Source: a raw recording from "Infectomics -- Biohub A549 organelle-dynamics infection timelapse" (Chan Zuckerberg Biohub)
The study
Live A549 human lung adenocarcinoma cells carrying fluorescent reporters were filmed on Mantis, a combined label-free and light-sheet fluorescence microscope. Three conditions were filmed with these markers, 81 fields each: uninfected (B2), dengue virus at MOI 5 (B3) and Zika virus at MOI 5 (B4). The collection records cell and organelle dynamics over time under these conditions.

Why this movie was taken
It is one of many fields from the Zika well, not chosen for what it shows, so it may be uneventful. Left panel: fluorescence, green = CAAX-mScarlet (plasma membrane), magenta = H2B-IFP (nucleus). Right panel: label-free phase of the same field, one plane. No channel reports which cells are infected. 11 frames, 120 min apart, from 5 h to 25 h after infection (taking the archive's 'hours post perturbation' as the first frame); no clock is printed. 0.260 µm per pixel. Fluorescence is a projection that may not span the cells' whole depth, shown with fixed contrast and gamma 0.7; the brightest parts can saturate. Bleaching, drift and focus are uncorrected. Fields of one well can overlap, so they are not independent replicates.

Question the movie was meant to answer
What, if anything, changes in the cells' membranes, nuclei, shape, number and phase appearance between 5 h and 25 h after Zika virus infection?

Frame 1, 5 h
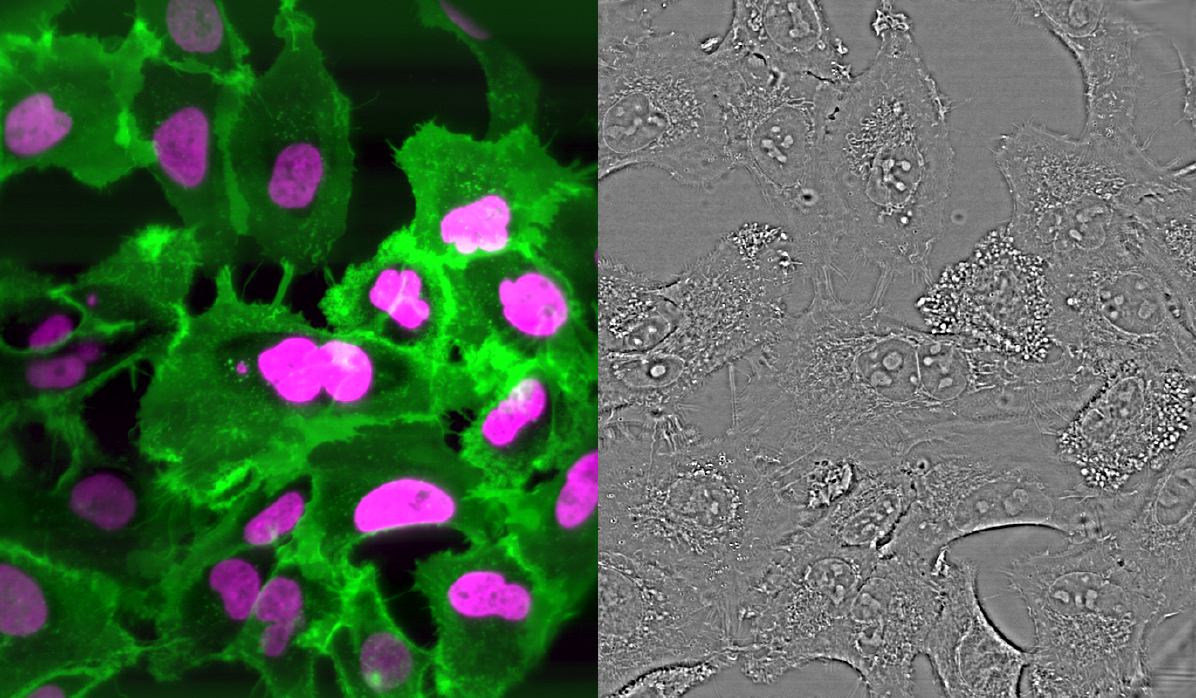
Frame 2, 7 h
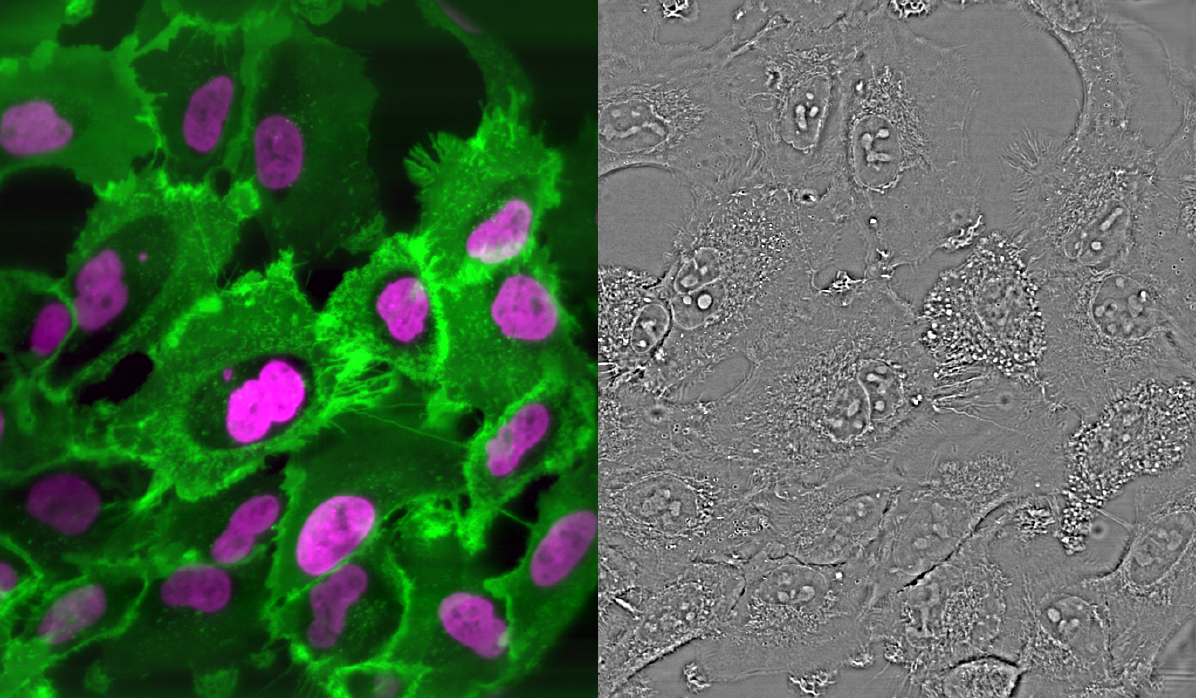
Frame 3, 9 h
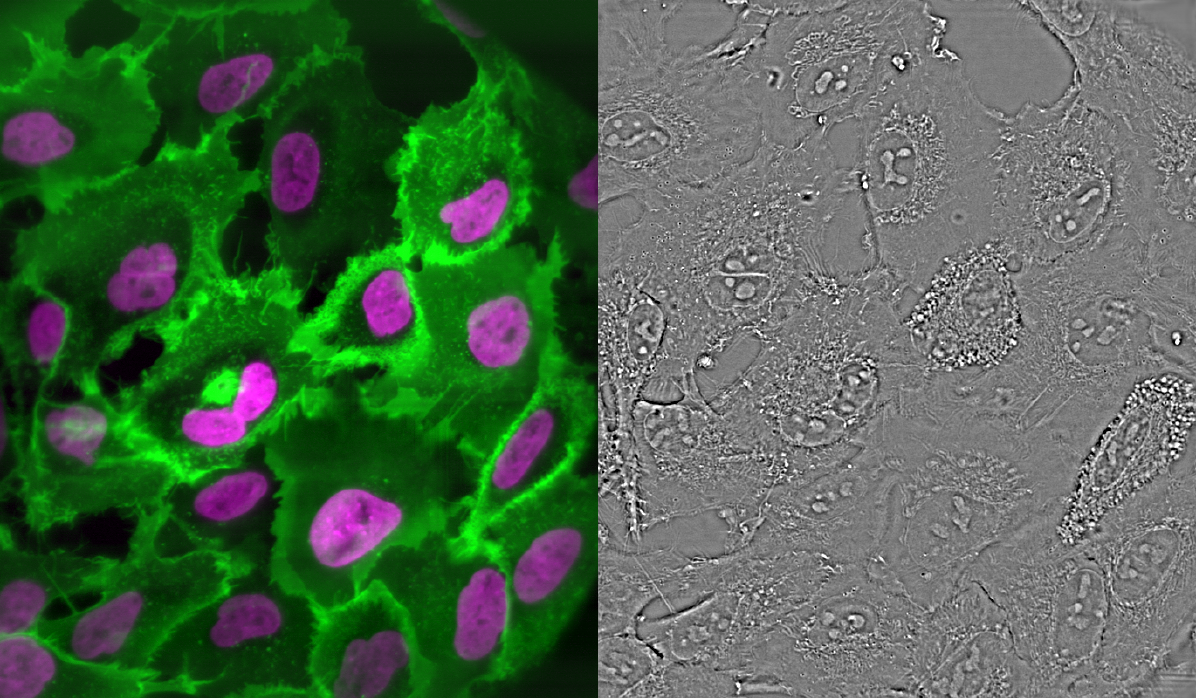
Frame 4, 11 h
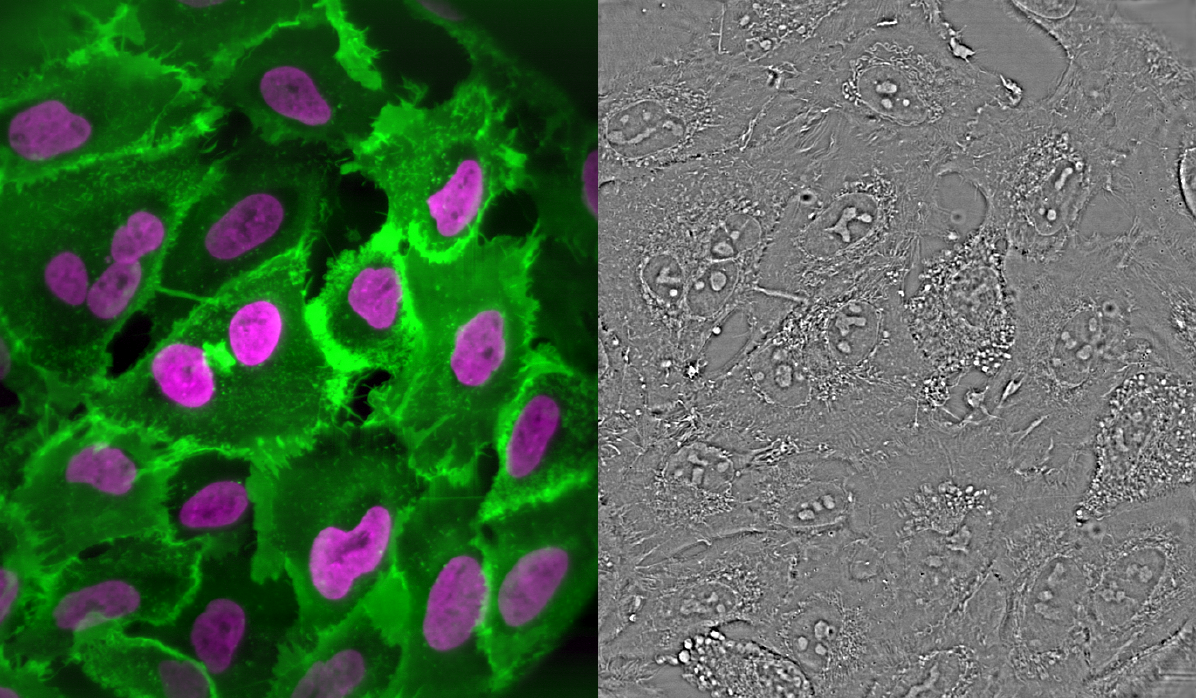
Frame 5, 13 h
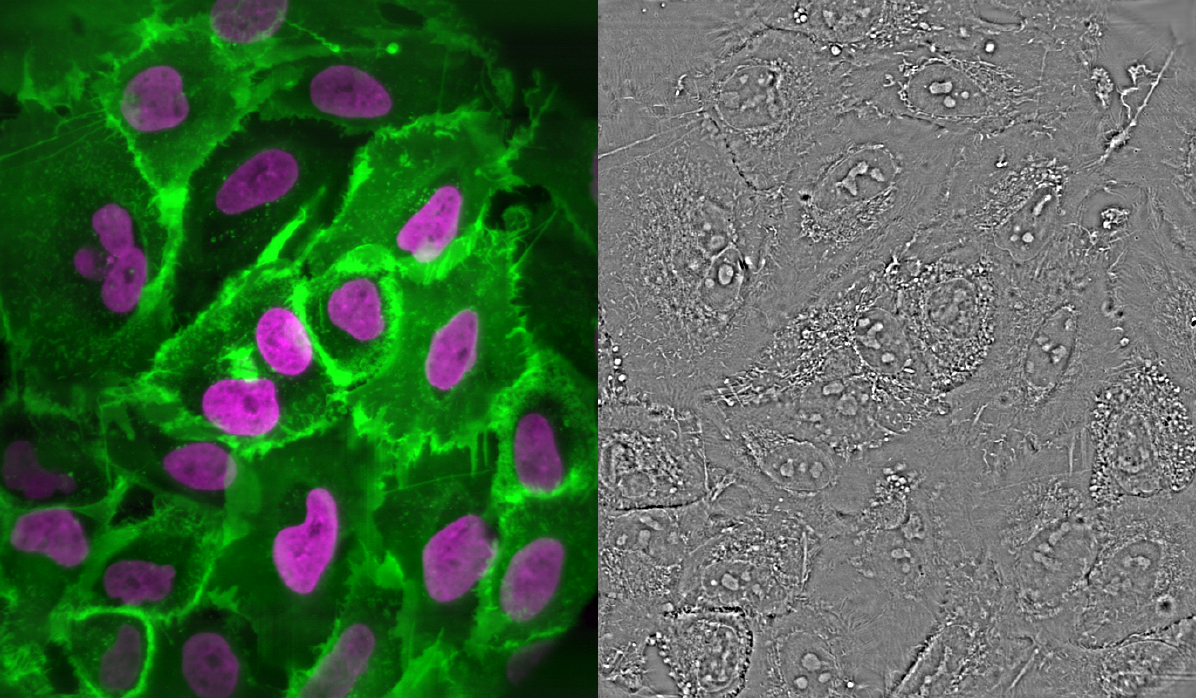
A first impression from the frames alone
A micronucleus loses its compact H2B signal as a large CAAX-positive cluster gathers, and outlasts that cluster. A compact H2B body at 5-7 h is a faint ring inside a dense CAAX patch at 9 h. The patch persists, shrinking, through 13 h, is a remnant at 15 h and gone at 17 h, while a faint H2B remnant was followed to at least 19 h. Micronuclear envelope rupture is established elsewhere. A transient gathering of prenylated-reporter membrane around such a body, with the body surviving, is not explained by the background. A compact micronucleus in the flat cell gathers none, which suggests that membrane recruitment follows a change of state. The paired nuclei splay at the same time, so a recycling or Golgi cluster around centrosomes could coincide by chance.

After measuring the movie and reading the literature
Membrane patch briefly surrounds a fading micronucleus
In one cell with two nuclei, in one of six movies examined, a small extra DNA body lost most of its histone signal as a large patch of membrane-marker signal appeared around it, and about eight hours later the patch had gone while a faint remnant stayed; the cause is untested.

What cannot be tested comes first. No envelope, import, endosome or Golgi marker was filmed, frames are 2 h apart, and there is no z-stack. So rupture, recruitment, membrane identity and order of events are all untested. The event was seen once: 1 cell, in 1 of 6 movies.

What is seen is clear. At 5 h and 7 h a compact H2B body, about 2.6 µm wide, lies beside the paired nuclei of a binucleate cell, with only ordinary CAAX puncta around it. By 9 h its integrated H2B has fallen about four-fold, far more than the neighbouring nucleus, and it is a faint ring or mesh of 3.2-3.6 µm. In the same interval a CAAX patch of about 90 µm² appears. In all four frames from 9 h to 15 h it lies within about 1.2 µm of the body while the nuclei splay. It is a ring around the body at 15 h and gone at 17 h, while the faint body remains at 17-19 h. In phase the patch is a smooth, granule-poor zone at 9-13 h, not present at 5-7 h.

Could the projection or processing have made it? Bleaching cannot produce the step, and display saturation hides detail but does not create a patch. The projection could place a surface fold over the body; the phase zone argues against this, in one plane. Bleed from green into red could supply up to a third of the weak 9 h ring, but the body is also visible before and after the patch.

Several results go against a general reading. H2B partly recovers by 13 h, so part of the drop may be depth sampling. Of four faint H2B bodies or lobes noted, only this one has a patch. Three cells with compact micronuclei have none, which agrees with the first reader's idea but does not test it. One of the two patch scans missed the 13 h frame, and at 15 h the patch contrast is not exceptional. None of the five other movies shows a counterpart, and nothing ties the event to Zika virus.

I therefore confirm the observation and hold the recruitment account at about 45% for this cell. A coincident recycling or Golgi cluster and digestion of an engulfed fragment remain live.

The nearest opened paper, PMC6465242, shows ER membrane filling collapsed micronuclei; PMC3967805 shows Lamp1 and LC3 vesicles beside micronuclei. What I did not find in print is a large prenylated-reporter patch that surrounds such a body and then clears while the body stays. With one event and a limited search, this is a lead for faster imaging with lamin, Rab11, Golgi and LAMP1 markers.

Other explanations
1. Recycling-endosome, Golgi or centrosome cluster that coincides with the body: about 25%.
For: juxtanuclear position, radial fringe at 9 h, nuclei splaying at the same time; 3 of 4 faint bodies or lobes lack a patch. Against: co-centred in 4 of 4 frames, ring around the body at 15 h, and no such patch found in 5 other movies. Binucleate cells without a micronucleus were not counted systematically, and a body carried to the centrosome would also be centred. Not excluded.

2. Engulfed apoptotic fragment being digested: about 17%.
For: dying cells and H2B fragments occur here; CAAX puncta surround the body at 5 h. Against: no CAAX shell at 5-7 h, no refractile vacuole in phase, patch far larger than the body.

3. Surface fold or ruffle, or a neighbour's process, at another depth: about 10%.
For: the fluorescence is a projection. Against: matching smooth zone in phase, hole and ring on the body, persistence beside moving nuclei.

4. Bleed, saturation or bleaching artefact: about 3%.
Bleed may add to the 9-13 h ring. It does not explain the compact body at 5-7 h, the ring at 17-19 h, or the patch.

5. Zika-induced membrane rearrangement unrelated to the body: under 5%.
0 of 2 other Zika movies show it, and infection of this cell is unknown.

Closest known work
Nearest opened paper: PMC6465242 (passages read). Collapsed CHMP7/ESCRT-III-positive micronuclei have ER membrane (PDI) enriched in their core, much more intense than elsewhere, and strong LAP2. Same: membrane gathered at a compromised micronucleus. What is left as new: a prenylated membrane reporter, a patch about 9-10 µm wide around a body of about 3.5 µm, and its clearing within hours while the body stays. The passages read do not describe these.

- PMC3967805 (passages read). Lamp1 and LC3 vesicles adjacent to CHMP4B-positive micronuclei, with autophagolysosomal degradation proposed. Same: endomembranes at micronuclei. Differs: fixed staining, no time course, no CAAX.
- PMC10559310 (abstract only). Cytoplasmic DNA is wrapped by ER-derived double membrane (exclusome). Differs: plasmid or extrachromosomal DNA, long-lived.
- PMC8605325 and PMC11445188 (abstracts only). Timing and imaging of micronuclear rupture.
- PMC5180086 (abstract only). Zika-linked mitotic abnormalities in neural progenitors; no membrane patch in the abstract.

Searches for CAAX or recycling-endosome accumulation at micronuclei gave no match in titles and abstracts. That is a limited search.

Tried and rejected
- A check's body and main-nucleus values were unreliable at 5-7 h because the body itself was segmented as a nucleus; replaced by a check. Its patch areas and offsets at 9-15 h are kept; at 11 h a check splits the body in two, so that centroid is the least certain.
- A check returned nothing and a check failed on a NaN; redone as checks.
- A check's list contains many nuclear-edge and debris hits and is not a census of micronuclei.
- A check's relative-contrast scan missed the 13 h patch and lists many membrane junctions; only the first 12 hits per movie were printed and a subset viewed. At 9 h the patch (4.4) exceeds every other printed hit (at most 2.6); at 15 h (2.0) it does not.
- Small CAAX foci lying on nuclei in uninfected and dengue movies were rejected as counterparts: smaller, over the nucleus, no H2B body.
- Faint green haze near the compact micronucleus in Zika other5 (21-23 h) was considered: diffuse and offset from the body, not counted as a patch.
- A virus effect was rejected for lack of a repeat or an infection marker.

